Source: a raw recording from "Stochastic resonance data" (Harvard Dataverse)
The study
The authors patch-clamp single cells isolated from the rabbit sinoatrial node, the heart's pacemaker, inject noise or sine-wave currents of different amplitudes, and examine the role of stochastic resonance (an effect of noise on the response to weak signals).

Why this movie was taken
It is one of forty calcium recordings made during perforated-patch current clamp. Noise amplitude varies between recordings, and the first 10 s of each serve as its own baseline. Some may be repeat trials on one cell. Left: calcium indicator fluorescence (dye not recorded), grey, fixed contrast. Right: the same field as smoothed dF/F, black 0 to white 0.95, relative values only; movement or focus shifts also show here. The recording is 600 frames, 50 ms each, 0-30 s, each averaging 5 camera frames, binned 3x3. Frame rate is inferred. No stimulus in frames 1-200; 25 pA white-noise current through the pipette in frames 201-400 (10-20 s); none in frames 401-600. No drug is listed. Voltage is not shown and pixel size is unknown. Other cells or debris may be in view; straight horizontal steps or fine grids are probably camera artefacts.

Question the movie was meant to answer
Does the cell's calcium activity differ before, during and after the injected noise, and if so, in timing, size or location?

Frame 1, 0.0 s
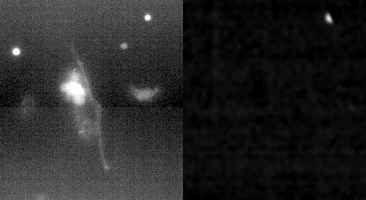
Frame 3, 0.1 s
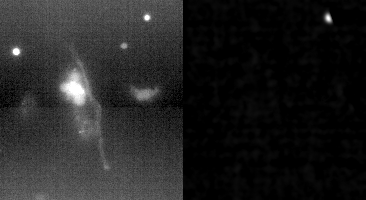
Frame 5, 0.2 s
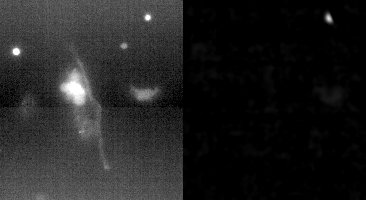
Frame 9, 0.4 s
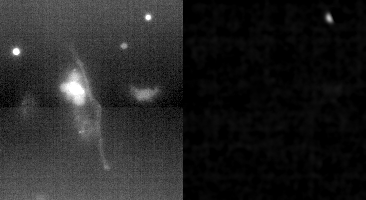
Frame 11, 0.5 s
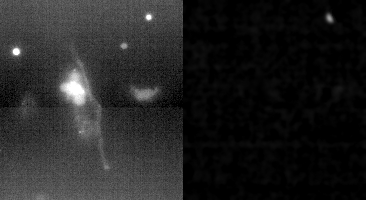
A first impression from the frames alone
Local calcium release is undetected until the cell has fired once, then appears in nearly every cycle. Seen: the limb shows no clear local release for 10 s or in the first 0.5 s of noise. Weak patches appear there by 11.2-11.3 s and again at 12.8 s, and strong streaks precede later beats, as at 14.5 s. Known: calcium entry during an action potential can refill stores, and store load and phosphorylation raise ryanodine-receptor opening. Inference: the beat may prime the release machinery, which then helps produce the next beat, giving a positive loop that could hold the beating state. This separates cause from consequence: in this cell, visible release did not lead the first beat but followed it.

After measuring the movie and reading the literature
Local calcium release appears after the first beat
In one silent heart pacemaker cell, no local calcium release could be detected until an injected noisy current made it fire once; local rises then appeared within 0.65 s and, from the third beat on, came at least a twentieth of a second before every beat, even after the noise stopped.

What could not be tested comes first: voltage, store calcium and a beat evoked without noise were not available, and the nearest natural example, recording 611, went against the idea that one beat is enough.

The observation itself holds. A sinoatrial cell silent for 10 s began to fire 0.6 s after a 25 pA noise current was switched on and continued after it stopped. No lower-limb event was detected in 195 baseline frames or in the first 11 noise frames. Releases below about 12% of a beat could be missed. One small whole-limb rise occurs at frame 203, just after noise onset; it looks like a subthreshold response (inference). Beat 1 then rises everywhere at once, and local patches follow at frames 225 and 234.

"Nearly every cycle" needs care. All 35 later cycles have a lower-limb event before the upstroke frame, including 19 of 19 after the noise, but only 14 of 35 have one at least 100 ms ahead. In most cycles the lead is one frame and may be where the beat's calcium rise begins rather than a separate release. It is not a simple product of frame averaging: beat 1 lacks it, and scaling beat 1's upstroke does not recreate it.

The interpretation, that a beat primes release, is partly supported. In 576 noise and beat are only 0.55 s apart and cannot be separated. Recording 575 helps: with noise on throughout, event frames were 1 of 45 before its single beat, then 25 of 45, 12 of 45 and 2 of 49. Release followed the beat and faded while noise continued. Against this, 575 had weak patches just before its beat and a few marginal events earlier, and 611 showed one marginal event frame in 60 after a beat without noise. The order therefore stands in 2 of 3 testable recordings. The growth of beats from 53 to 99 counts fits store loading, but store load, phosphorylation and a causal loop are untested, and membrane potential could explain the same order.

The source preprint already reports awakening by noise, larger local releases under noise, persistence of firing, and store loading or kinase signalling as possible causes. The nearest other paper opened, PMC8063038, found releases in all dormant guinea-pig cells, linked weak release to missing beat-induced calcium influx, yet reported comparable store content. What remains new is modest: detectable local release starting after a noise-evoked beat, without drugs, in two recordings. A decisive test is one brief evoked beat in a silent cell, against subthreshold noise without a beat, with voltage recorded and release counted.

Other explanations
1. Noise recruits release and beat 1 merely came first: about 20%. For: the source reports larger local releases under noise in 5 dormant cells; frame 203 shows the cell felt the noise; 611 had little release after a beat without noise. Against: 19 of 19 cycles after noise keep the lead; in 575 noise before the beat gave 1 of 45 event frames against 25 of 45 after, and release fell while noise continued.

2. Membrane potential, not calcium history, differs between states (for example hyperpolarisation after a beat with recovery of calcium channels): about 20%. It could equally explain the order. Voltage was not available.

3. The lead is only the starting point of each beat's calcium rise: about 30% for most cycles, and compatible with the main account. For: only 14 of 35 cycles have an event 100 ms or more ahead. Against: isolated patches at 225 and 234 with no beat for over 0.5 s; no lead at beat 1.

4. Small release was always there and only grew: about 40%, compatible with all the above. For: sensitivity limit; releases in all dormant cells of PMC8063038. Against: no excess structure in the baseline limb.

5. Artefact: below 3%. See tried_and_rejected.

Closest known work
PMC13174630 (source preprint; opened, read in part). Same: dormant rabbit cells, noise, local releases, memory of firing, store-loading idea. Differs: stresses noise amplifying calcium signals BEFORE the first beat; does not, in the text read, place local release relative to it.

PMC8063038 (nearest other paper; opened, passages). Same: dormant cells passing to firing with local releases growing, synchronising and peaking just before upstrokes; says lack of regular beat-induced calcium influx lowers cytosolic calcium and weakens release. Differs: guinea pig, cAMP or beta-adrenergic drive; releases present at baseline in all cells; store content comparable in dormant and firing cells. Left as new: onset of detectable local release after a noise-evoked beat without drug, in two recordings.

PMC8997967, PMC5612473, PMC3695077, PMC9780451: not opened, search openings only. Respectively: Cav1.3 and beta-adrenergic awakening in mouse; late-diastolic releases tied to cycle length (two papers); a model of dormant-cell communities.

PMC4327306: keyword look returned no match.

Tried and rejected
Camera seam (row 107): rejected, since the lead lies at rows 120-155 and is absent at beat 1. Axial residual at the bend (rows 97-110) is slow decay, not counted. dF/F display floor and smoothing: avoided by using the left panel. Frame averaging (5 camera frames) and binning: could hide brief or small releases and blur one-frame leads, but a scaled beat-1 upstroke does not mimic the lead (z 2.1 at most). Prior filtering by the depositors cannot be excluded; neighbouring frames share noise (r 0.18), so timing is good to about 0.1 s. No excerpting: all 600 frames used; no obvious duplicates. Slow upper-limb drift in frames 1-200 was treated as drift. Focus steps in 575 (near 55 and 133) may cause its marginal event at 136; those at 30 and 113 are unexplained. A slower 575 measure, not drift-corrected within windows, shows excess to about frame 440 (z 7.6-9.8 in 401-440), whereas the rise detector finds 0 events after 402; I rely on the latter for timing. My first version said 575 fades after noise ends; the equal-window count shows it fades during noise, and this is corrected. The 596 baseline window was only 12 frames, so its z values are rough.

